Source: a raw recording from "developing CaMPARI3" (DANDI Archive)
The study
CaMPARI is a fluorescent calcium sensor that violet light converts permanently from green to red while calcium is high. It also dims reversibly on binding calcium. To develop CaMPARI3, the authors expressed CaMPARI1 and candidate variants in mice with viral vectors and compared them by two-photon imaging of living visual cortex.

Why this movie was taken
It is one of many recordings for comparing variants. Mouse phpV15-1 (P60, sex unknown) received CaMPARI1 variant 15 by retro-orbital PHP.N-capsid virus. Imaging was at 950 nm, about 110 µm deep, during visual stimulation of unrecorded type and timing. Left: fluorescence; a calcium rise should darken a cell. Right: same area, dimming below each pixel's 85th percentile in noise units, so dimming appears white. Frames are 0.4 s apart (12 raw frames averaged), 0 to 59.6 s; no scale is recorded. It is a small crop and short excerpt, placed to include the clearest local dip in the authors' traces, so not a random sample. It is smoothed, with fixed contrast; motion and bleaching are uncorrected. Flickering mottle is noise; movement, bleaching, stray light or vessel shadows can also show. No structures are labelled.

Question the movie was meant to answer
Does the fluorescence of this variant change locally during the recording, and if so where, when and for how long?

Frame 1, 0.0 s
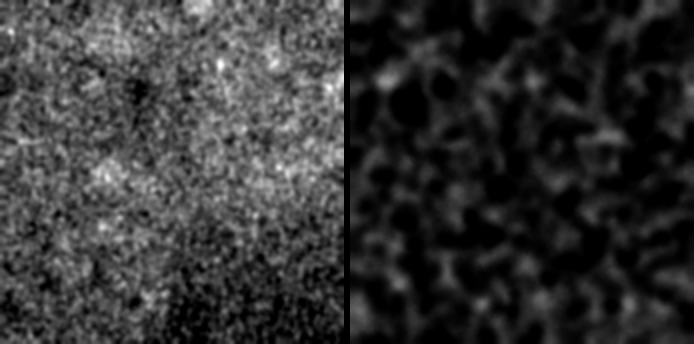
This is upper visual cortex in a living mouse, about 110 µm deep, probably near the layer 1 to layer 2/3 border, where neuronal cell bodies sit in a dense neuropil of dendrites, axons and synapses. Cells reached by the virus make CaMPARI1 variant 15, in which calmodulin and its target peptide are coupled to a fluorescent protein. Purified CaMPARI1 binds calcium with a half-saturation near 135 nM [PMC6202339], close to typical resting calcium, so some sensor may already be bound at rest; this variant's affinity is not given. Spikes open voltage-gated calcium channels, calmodulin grips its peptide, and the chromophore dims until pumps and exchangers clear the calcium. The recording asks whether that reversible dimming appears in particular cells during visual stimulation; no violet conversion is described for it.

At the start, the tissue gives a weak, diffuse signal consistent with sensor spread through neuropil. A few brighter patches, including one rounded one, may be expressing somata. The small dark gap above it could be a vessel or an unlabelled cell, and the broad dim corner of tissue could reflect vessel shadow or sparse expression. The dimming map holds only faint mottle, so no cell shows a convincing calcium rise yet, though one frame cannot establish a resting baseline.

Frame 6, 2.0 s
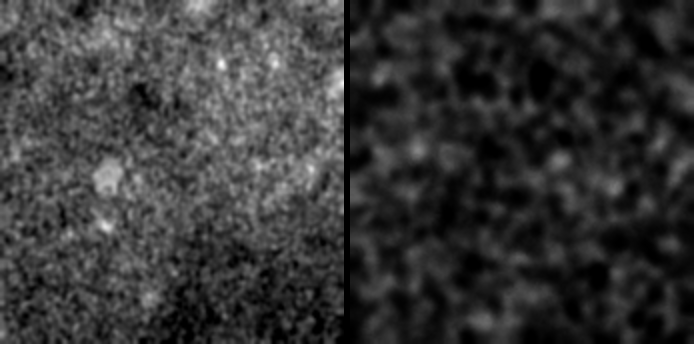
The cortex dims weakly as a whole by 2.0 s, and no neuron shows a calcium rise of its own. The rounded bright patch left of centre, most likely an expressing soma, looks vague at first and compact later, but its brightness above the neuropil hardly changes. The opening frame is grainier than the rest, which accounts for the apparent sharpening. A bright spot just below it, perhaps a dendrite or small process in cross-section, grows clearer over the same frames. A faint thin process runs sideways from that spot around 0.8 to 1.2 s, and a smaller round profile lies further down.

The dimming map is weakest near 0.8 s, then rises diffusely across neuropil without outlining a cell. Calcium entering many dendrites and axons together could do this, since neuropil in mouse visual cortex responds to gratings and fluctuates coherently over distance [PMC5519560]. A fluctuation in excitation or more light-absorbing blood above the plane would look the same. The structures hold their places, so nothing here requires the plane to have moved.

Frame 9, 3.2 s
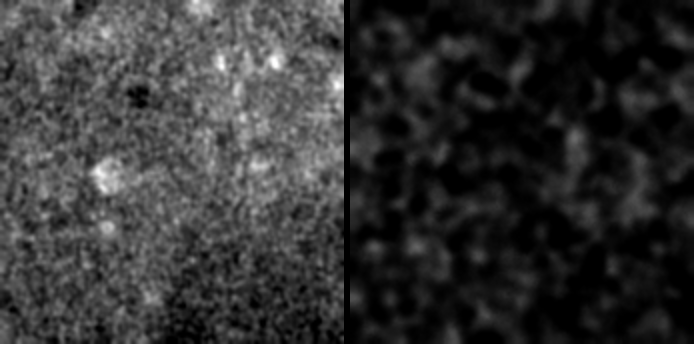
The presumed soma brightens while the broad dimming begins to lift, so this neuron is moving away from a calcium rise rather than into one. Its signal above the surrounding neuropil climbs by about a third between 2.0 and 3.2 s. Sensor unbinding after earlier activity would do this, but the change only modestly exceeds what grain produces in unlabelled tissue, and nothing before it showed a clear dip.

The whole-field dimming peaks near 2.4 s, touching the sparsely labelled corner as well, then recedes. That spread suits a shared change in excitation or blood absorption, or calcium across the neuropil; no single cell is outlined.

Of the two bright spots at the upper right, probably dendrites or other processes cut across, the right one strengthens most. A faint narrow streak in the nearby neuropil is clearest at 3.2 s. A local calcium rise in a process could look like this, though it barely exceeds the mottle. If it is calcium, it should deepen and then recover while its neighbours hold still.

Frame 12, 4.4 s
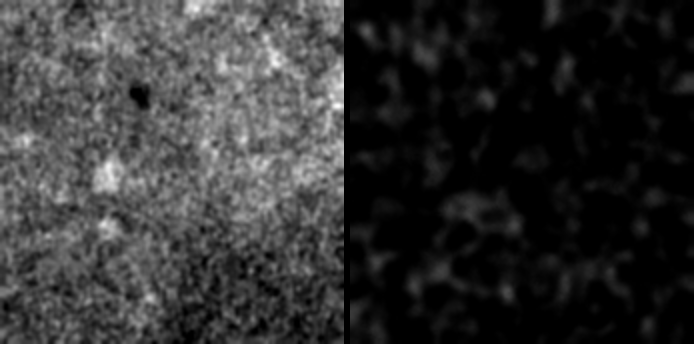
The cortex brightens as the broad dimming clears, and no neuron shows a convincing calcium rise. The faint streak in the upper-right neuropil weakens by 3.6 s and is gone by 4.0 s. It never deepened, so it fails the earlier test and was probably noise.

The neuropil gains light and the dimming map darkens across it, as a shared fall in calcium, a recovery in excitation or less blood absorption would each produce. The two presumed process cross-sections lose strength meanwhile, but small structures in this recording flicker about as much as equally small patches of unlabelled neuropil, so this does not show tissue entering or leaving focus. The dark gap stays in place.

The presumed soma stays bright, the opposite of calcium-bound sensor. Just below and to its right, a weak irregular dimming patch develops from 3.6 s and spreads by 4.4 s. It lies over neuropil rather than the soma and barely exceeds the mottle, so local calcium remains only a possibility.

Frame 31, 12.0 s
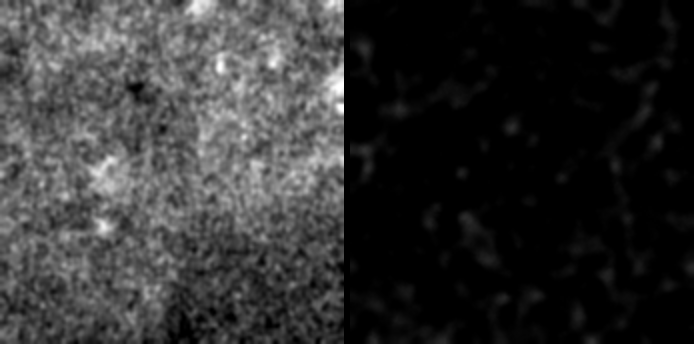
A large bright structure cut off by the border of the field, beyond the two upper process cross-sections, brightens strongly by 6.0 s and then stays bright. Its signal above neuropil nearly doubles. It may be part of another expressing soma, and calcium clearance with sensor unbinding would restore its light this way; because it is cut off, a small displacement is also possible, though the other structures keep their positions.

The presumed soma on the left shows no calcium rise over these 7.6 s. It stays brighter than its surroundings, and the irregular dimming patch beside it is gone by 5.6 s, when nearly the whole map is empty. Its disappearance along with the surrounding mottle weakens the case for local calcium there.

The whole tissue dims slightly near 7.2 s and more near 9.6 to 10.0 s, sparsely labelled corner included, and has largely recovered by 12.0 s. Synchronous synaptic input could raise calcium across neuropil, and the unknown stimulus timing leaves that open. A fluctuation in excitation or light-absorbing blood could also dim everything together, and the lack of any cell outline favours such a shared cause.

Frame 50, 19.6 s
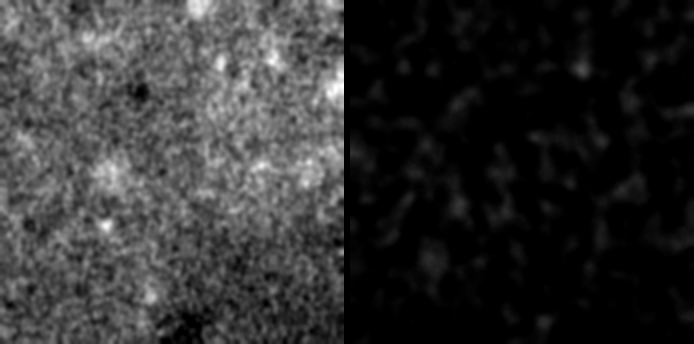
The presumed soma gives a weak, brief candidate for a calcium rise. Between 14.0 and 15.2 s it loses about a third of its signal above neuropil, deepest at 14.8 s, and recovers by about 16.0 s. The dimming patch over it is the first to coincide with its body, and at that moment it is slightly stronger than at any other equally large place in the map. A few spikes could bind enough sensor to do this, but the loss is no larger than the greatest swings that grain produces elsewhere, so it stays unproven.

The whole map rises weakly around 14.0 and 17.2 s and is nearly empty by 18.4 s, which favours a common cause such as changing blood absorption or excitation, though neuropil-wide calcium is not excluded.

The other labelled structures hold their places, and the bright structure at the border of the field stays bright throughout, with no dip of its own. The fading and return of the small process cross-sections is within the grain and is not evidence that the tissue moved.

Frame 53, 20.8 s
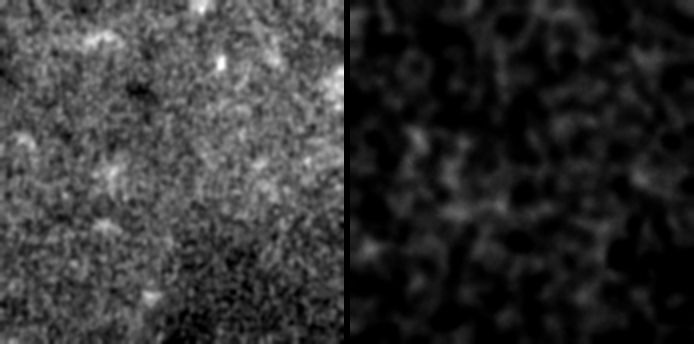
The cortex dims weakly and broadly while the presumed soma begins to dim more than its surroundings. The soma's signal above neuropil is steady until 20.4 s, then drops by about a quarter at 20.8 s, and a dimming patch reaches its left edge. Calcium entering this neuron could do this, though a single step proves little.

The broad dimming covers much of the neuropil by 20.8 s. A shared change in excitation or blood absorption would do that, and so would synaptic calcium in many dendrites and axons at once.

A dimming patch just below the soma, already faint at 19.6 s, strengthens through 20.4 s, then flattens and joins a neighbouring patch. Calcium in nearby dendrites is possible, but it is little stronger than other mottle. The bright structure at the border of the field also starts to lose light. The small processes and dark gap keep their positions, and their flicker does not exceed the grain, so tissue movement is not shown. Continued deepening over the soma itself, followed by recovery, would favour calcium.

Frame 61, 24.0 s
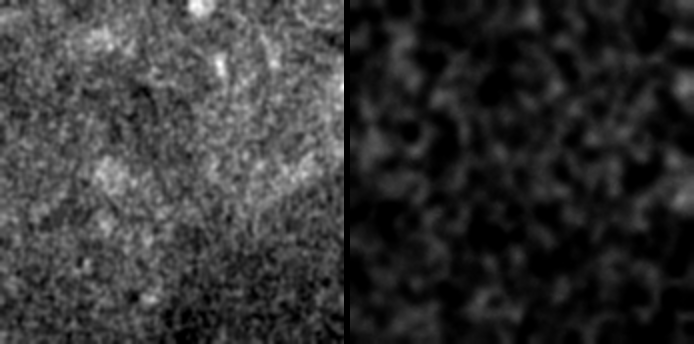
The presumed soma now shows a clear local dimming, probably a transient calcium rise. By 21.2 s dimming is concentrated over its body, and at 21.6 s, the deepest point, it has lost about two thirds of its signal above neuropil. A compact patch remains there at 22.0 s although the rest of the map has largely cleared, so a shared loss of excitation or blood absorption no longer explains it. The patch weakens by 22.8 s, and by 24.0 s the soma is bright and rounded again. This meets the test of deepening then recovering; about 2 s would suit a short burst of spikes, with calcium then cleared and the sensor unbinding.

Movement is a weak rival. The dip far exceeds anything grain produces elsewhere, while the process below, the lowest profile, the upper cross-sections and the dark gap remain in place. Vertical processes could survive a small depth shift, so defocus is not fully excluded.

The bright structure at the border of the field fades in place and is dimmest at 24.0 s, together with another broad dimming. Calcium there is possible, but the overlap makes its cause uncertain. A second patch by the neuropil's lower margin is brief.

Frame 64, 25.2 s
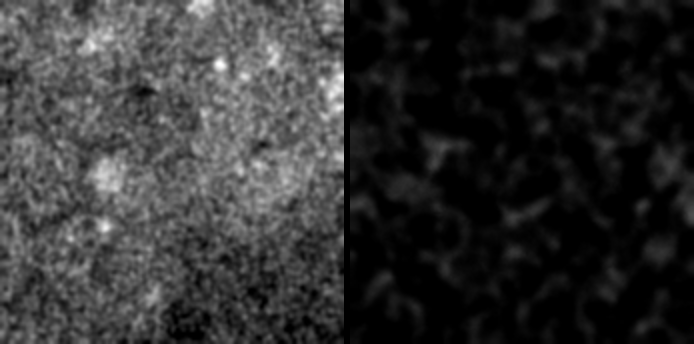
The cortex returns toward its brighter level, and no neuron shows a new convincing calcium rise. The diffuse dimming recedes through 24.4 s and is sparse by 24.8 to 25.2 s. Because neuropil and soma brighten together, a shared change in blood absorption or excitation remains likely, though calcium being cleared from many cells at once would look similar.

The presumed soma stays bright and becomes more compact, so its earlier dip has not resumed. The small processes and dark gap keep their positions, and their brightness varies no more than grain allows, so this brightening need not be refocusing and does not weaken the dip near 21.6 s.

The bright structure at the border of the field recovers from its 24.0 s minimum to near its earlier level by 25.2 s, and the dimming over it weakens. It faded and returned within a few seconds without moving, as calcium entry and clearance would allow. Because it did so in step with the broad dimming and is cut off by the border, its cause stays open.

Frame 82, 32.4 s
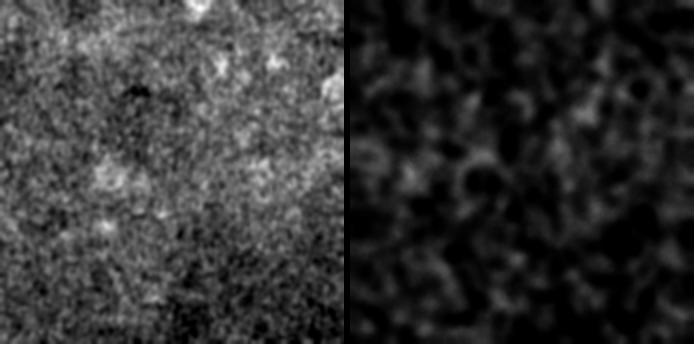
The presumed soma now undergoes the clearest local dimming so far, probably a transient calcium rise from a burst of spikes. It is bright at 26.8 s, has almost merged with the neuropil by 27.6 s and is dimmest at 28.0 s, when nearly all its signal above neuropil is lost. A compact, cell-sized dimming patch covers its body while the rest of the map rises only slightly. Most of the light is back by 29.2 s, and the patch is a faint remnant at 30.0 s. Onset within about 1.2 s would fit rapid calcium entry. The main recovery, also about 1.2 s, is quicker than purified CaMPARI1 releases calcium (0.29 per second [PMC6202339]); body temperature and this variant could make release faster.

Defocus fits poorly, because the small process below, the lowest profile, the upper cross-sections and the dark gap all remain visible in place. A small depth shift that spares only vertical processes is not excluded, but a second large dip in the same cell strengthens the earlier candidate. At 32.4 s dimming spreads through the neuropil while the soma keeps its contrast, again favouring a shared cause.

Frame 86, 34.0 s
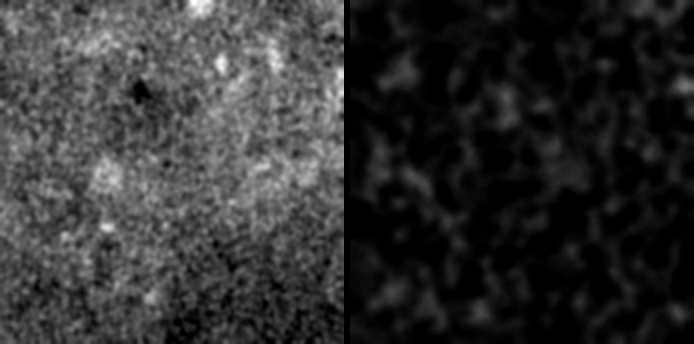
The cortex recovers from its broad dimming while the presumed soma stays bright, so this neuron shows no further calcium rise. Dimming thins across the neuropil from 33.2 s and is sparse by 34.0 s. Its spread and loss without outlining the soma again suit a shared change in blood absorption or excitation, although neuropil-wide calcium remains possible.

The bright structure at the border of the field behaves differently. Its signal above neuropil falls by about a third between 32.4 and 34.0 s, and dimming persists over it as the rest of the map clears. It fades where it stands, without sliding across the border. If it is part of a labelled soma, calcium entry could explain this, and recovery while its neighbours hold still would support that.

A small patch in the neuropil right of centre is also local: it is most compact at 33.2 to 33.6 s and has dispersed by 34.0 s. Brief calcium entry into a dendrite or axon cluster could do this, but no labelled process matches it and it barely exceeds the mottle.

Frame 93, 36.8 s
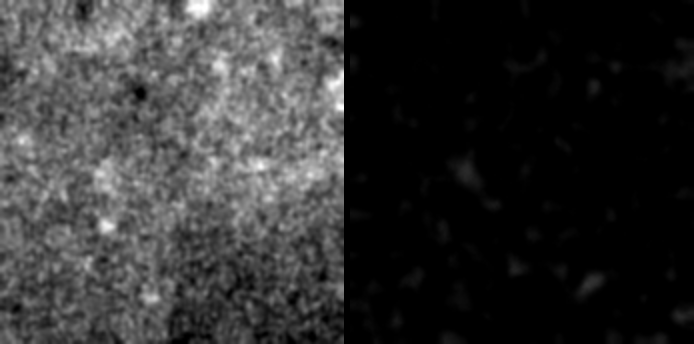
The presumed soma shows a smaller local dimming, soon after the structure at the border of the field passes through one of its own. The border structure is dimmest at 34.8 s, with about half its earlier signal above neuropil, and is back to its earlier level by 36.8 s. It fades and returns in place, further than grain explains, so calcium in a cell there is plausible.

The soma stays bright to 35.2 s while broad dimming strengthens around it, then loses about two fifths of its signal by 36.0 s under a compact, cell-sized patch. The patch is weaker at 36.4 s and a small remnant at 36.8 s, when the rest of the map is almost empty, so shared excitation or blood absorption cannot explain it alone. A brief spike burst followed by calcium clearance would fit. The dip is much shallower than the one at 28 s, so confidence is lower.

The small process below stays bright and the other profiles keep their positions. The soma's uneven recovery and the blurring of the dark gap are no larger than the grain, so displacement is not shown.

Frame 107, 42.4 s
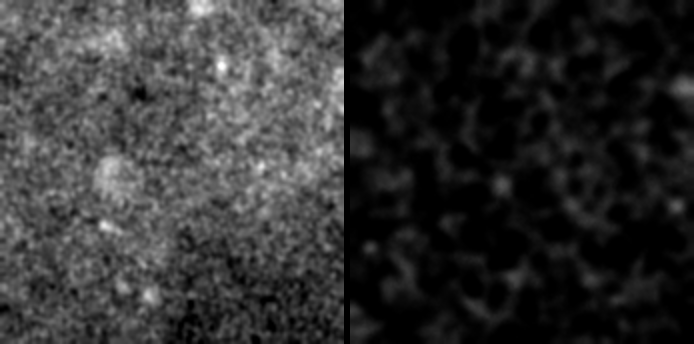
The presumed soma completes its recovery and shows no further calcium rise. The remnant over it is gone by 37.6 s, so the 36 s dip lasted under about 2.5 s, and the soma is distinctly bright again by 38.8 s. If calcium caused the dip, pumps and exchangers had largely cleared it by then; the map stays almost empty through 39.6 s.

From 40.4 s the neuropil dims broadly, with a first weak peak near 41.2 s, while the soma keeps its brightness without a dimming patch. Neuropil-wide calcium could do this, as could blood absorption or excitation. The bright structure at the border of the field, which had regained its light by 40.4 s, loses about half its signal above neuropil by 42.4 s. It again dims in place and together with the neuropil, as it did near 24 and 35 s, so a cell there may share the input that reaches the neuropil, or a shared cause may affect it more.

The small profiles flicker without shifting. A small patch in neuropil beside the soma, seen only at 42.4 s, is too brief to call a response.

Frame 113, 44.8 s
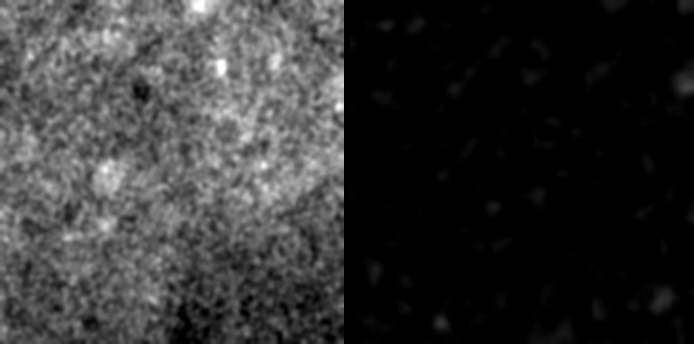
The cortex passes the peak of its broad dimming at about 42.8 to 43.2 s and recovers quickly after 43.6 s, leaving the map nearly empty by 44.8 s. The presumed soma shows no calcium rise: it stays brighter than the neuropil and has no dimming patch of its own.

The whole episode lasted about 4 s. Neuropil-wide calcium could rise and clear on that scale, and so could a slow change in blood absorption. Small structures keep their positions as the light returns, so the recovery need not come from a moving plane.

The bright structure at the border of the field is dimmest at 42.8 s, with well under half its earlier signal above neuropil, and stays low to 44.8 s after the neuropil has recovered. That lag separates it from the shared dimming and suits calcium lingering in one labelled cell or process, with the sensor slow to release it. Because the structure is cut off by the border, a very local displacement cannot be ruled out.

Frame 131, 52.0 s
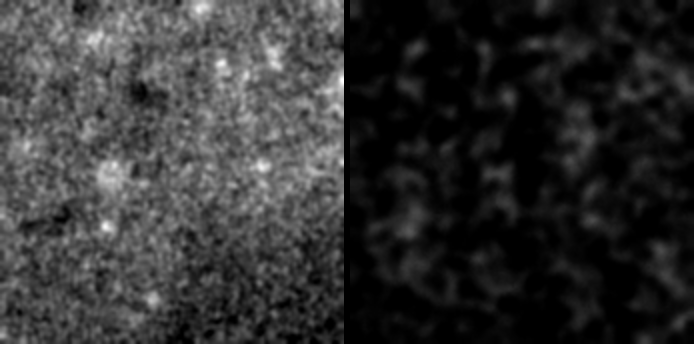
The presumed soma stays in its bright state, as expected when little of its sensor holds calcium, and shows no new dip. It is large and round from 46.0 to 49.6 s, brightest at 49.6 s, while the dimming map is nearly empty. The structure at the border of the field regains its light by 46.4 s, about 2 s after the neuropil, completing a dip that began near 40.8 s. It fades again briefly near 49.6 s with most of the map clear, too small a change to call.

By 50.8 s the neuropil begins another broad dimming, stronger at 52.0 s. The soma fades slightly but gets no patch of its own, so a shared optical or blood change remains likelier than spiking in this cell; neuropil-wide calcium is not excluded.

A dark oblique strip left of the process below the soma, probably a capillary or unlabelled process, is easy to see now. It has lain there faintly since the start, as has a thin bright process along its lower side, so neither is a new arrival. Their persistence, with the small profiles in their usual places, speaks for a stable plane.

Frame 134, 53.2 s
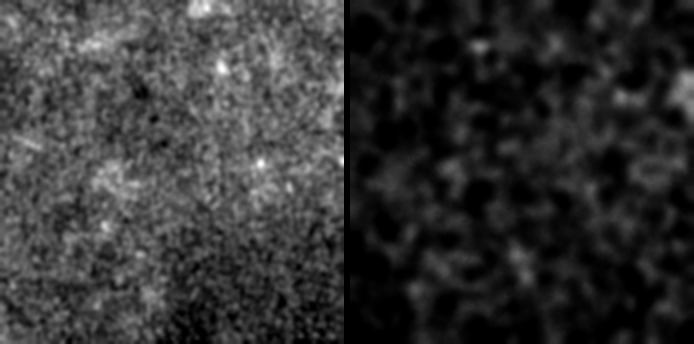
The presumed soma starts to dim more than its surroundings while the cortex continues its broad dimming. Its signal above neuropil falls by about two fifths between 52.0 and 53.2 s. Only a weak patch touches its upper-left edge at 53.2 s, because the map rises everywhere at once, but the fall relative to the adjacent neuropil is larger than the shared dimming accounts for. Calcium entry during a run of spikes could do this; whether it lasts and recovers will decide.

The structure at the border of the field also dims steadily, losing about a quarter of its signal, and its patch strengthens. Soma, border structure and neuropil therefore decline together, which suits input shared by many cells, or a shared optical cause acting on all of them.

A neuropil patch right of centre is densest around 52.4 to 52.8 s, then dissolves into wider dimming by 53.2 s. Synaptically driven calcium in local dendrites and axons could do this, but no labelled process matches it. The dark strip sinks into the grain, and the small profiles stay in place, so movement is not evident.

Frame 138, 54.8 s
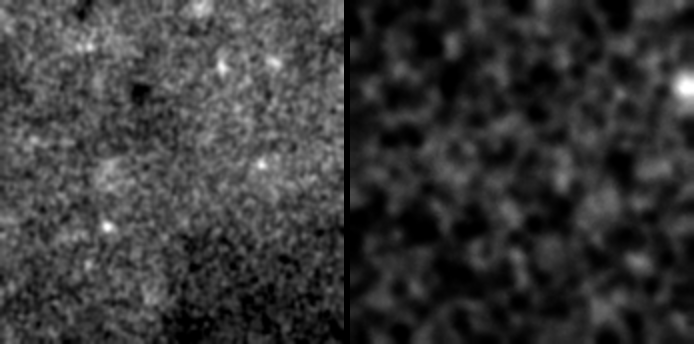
The presumed soma stays dim, and the structure at the border of the field now dims strongly, so two labelled sites hold a local fall in light through the same broad dimming. The soma has about two thirds of its earlier signal above neuropil from 53.2 to 54.8 s. This is shallower but already longer than its dips near 21.6 and 28 s, as prolonged firing and sustained calcium would give; a shared loss of light explains only part of it.

The border structure loses about half its remaining signal between 53.2 and 54.8 s, and its dimming patch rises well above the mottle. Calcium binding the sensor in a cell there would explain this. The structure fades where it stands, and the dark gap, the upper cross-sections and the process below the soma keep their positions, which makes sideways displacement unlikely. A depth shift cannot be fully excluded, since vertical processes would survive it.

A faint, rounded patch at the neuropil's lower edge persists from 54.4 to 54.8 s; with no labelled soma beneath it and broad dimming present, it is only a weak candidate.

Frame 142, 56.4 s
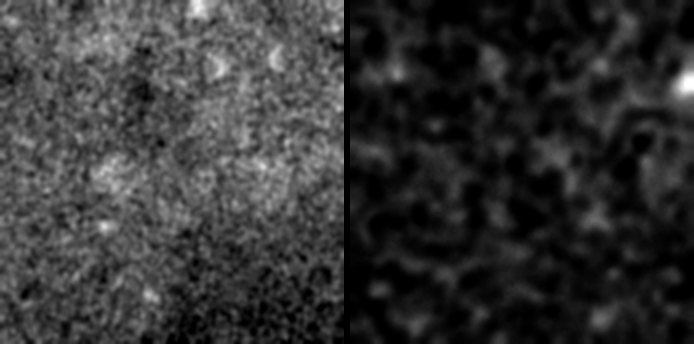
The structure at the border of the field reaches its deepest dimming, with about three quarters of its signal above neuropil gone from 55.2 to 56.4 s, while light starts to return elsewhere. A loss of excitation or greater blood absorption shared by the whole field cannot explain that. The small profiles and dark gap remain where they were, so a sustained calcium rise in a cut-off soma or process is at least as likely as displacement.

The presumed soma is still dim, with a patch over its body that at 55.2 s is stronger than at any other equally large place except over the border structure. By 56.4 s the patch is fading and the soma is slightly brighter, though still below its level at 52.0 s. Its dip has now lasted more than 3 s. Grain does not produce falls this deep and long elsewhere in the tissue, so this is a fourth candidate, weaker than the 28 s dip and clouded by the broad dimming. A longer train of spikes could do it.

The broad dimming peaked near 54.8 s, the strongest since the opening seconds, and now recedes across the neuropil.

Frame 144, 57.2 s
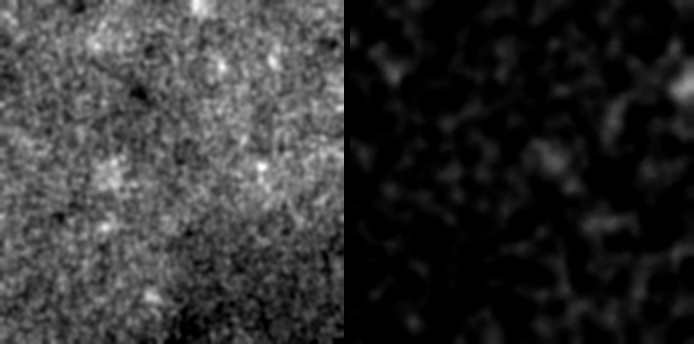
The cortex brightens again across its neuropil, and both local dimmings begin to reverse. The structure at the border of the field gains light slightly by 56.8 s and clearly by 57.2 s, regaining about half of what it lost. The presumed soma also brightens step by step and is nearly back to its level before the dip, with no dimming patch of its own by 57.2 s. Calcium clearance and sensor unbinding would restore both this way. Their recovery together with the neuropil fits activity shared across the local network, but also a shared optical change that adds to real local dips.

The dark gap and small profiles keep their places, so a returning plane is not needed to explain the light.

As the mottle clears, a rounded patch right of centre and a short oblique streak above and to its right remain faintly dim. The patch lies near the one seen around 33 and 52 s, so recurrent calcium in local dendrites or axons is possible, but no labelled process matches it. The streak could equally be a capillary or gap.

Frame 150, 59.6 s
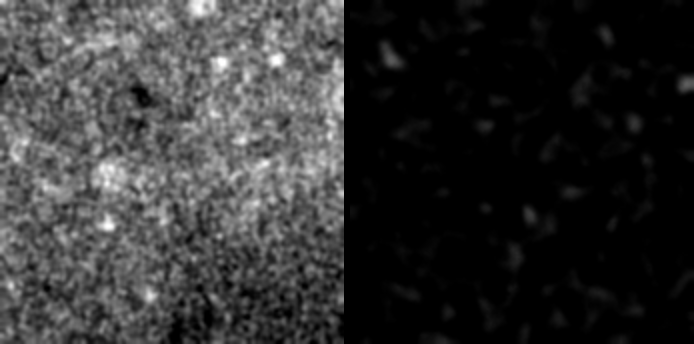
The cortex ends with neuropil and presumed soma both bright, as expected when little sensor holds calcium. The rounded patch right of centre and its neighbouring streak are essentially gone by 58.0 s, and the whole map is nearly empty by 58.4 s, so neither becomes a sustained neurite response. The soma is round and fully recovered by about 58 s. The border structure regains only part of its light, staying below its level at 52.0 s, so its recovery is incomplete.

Scattered patches at 59.6 s, including one at the upper left, are weak and coincide with grainier signal, so they are not events. Positions of the profiles and dark gap have changed little over the minute.

Across the movie, the soma dims locally near 21.6, 28.0 and 36.0 s for roughly 2 s each, and more shallowly from about 53 to 57 s. The 28 s dip most resembles spike-driven calcium, with the 21.6 s dip close behind. The border structure dips near 24, 35, 43 and 55 s, always with broad dimming. Calcium is the likeliest cause of the soma's large dips, but depth movement and shared optical changes keep it unproven.

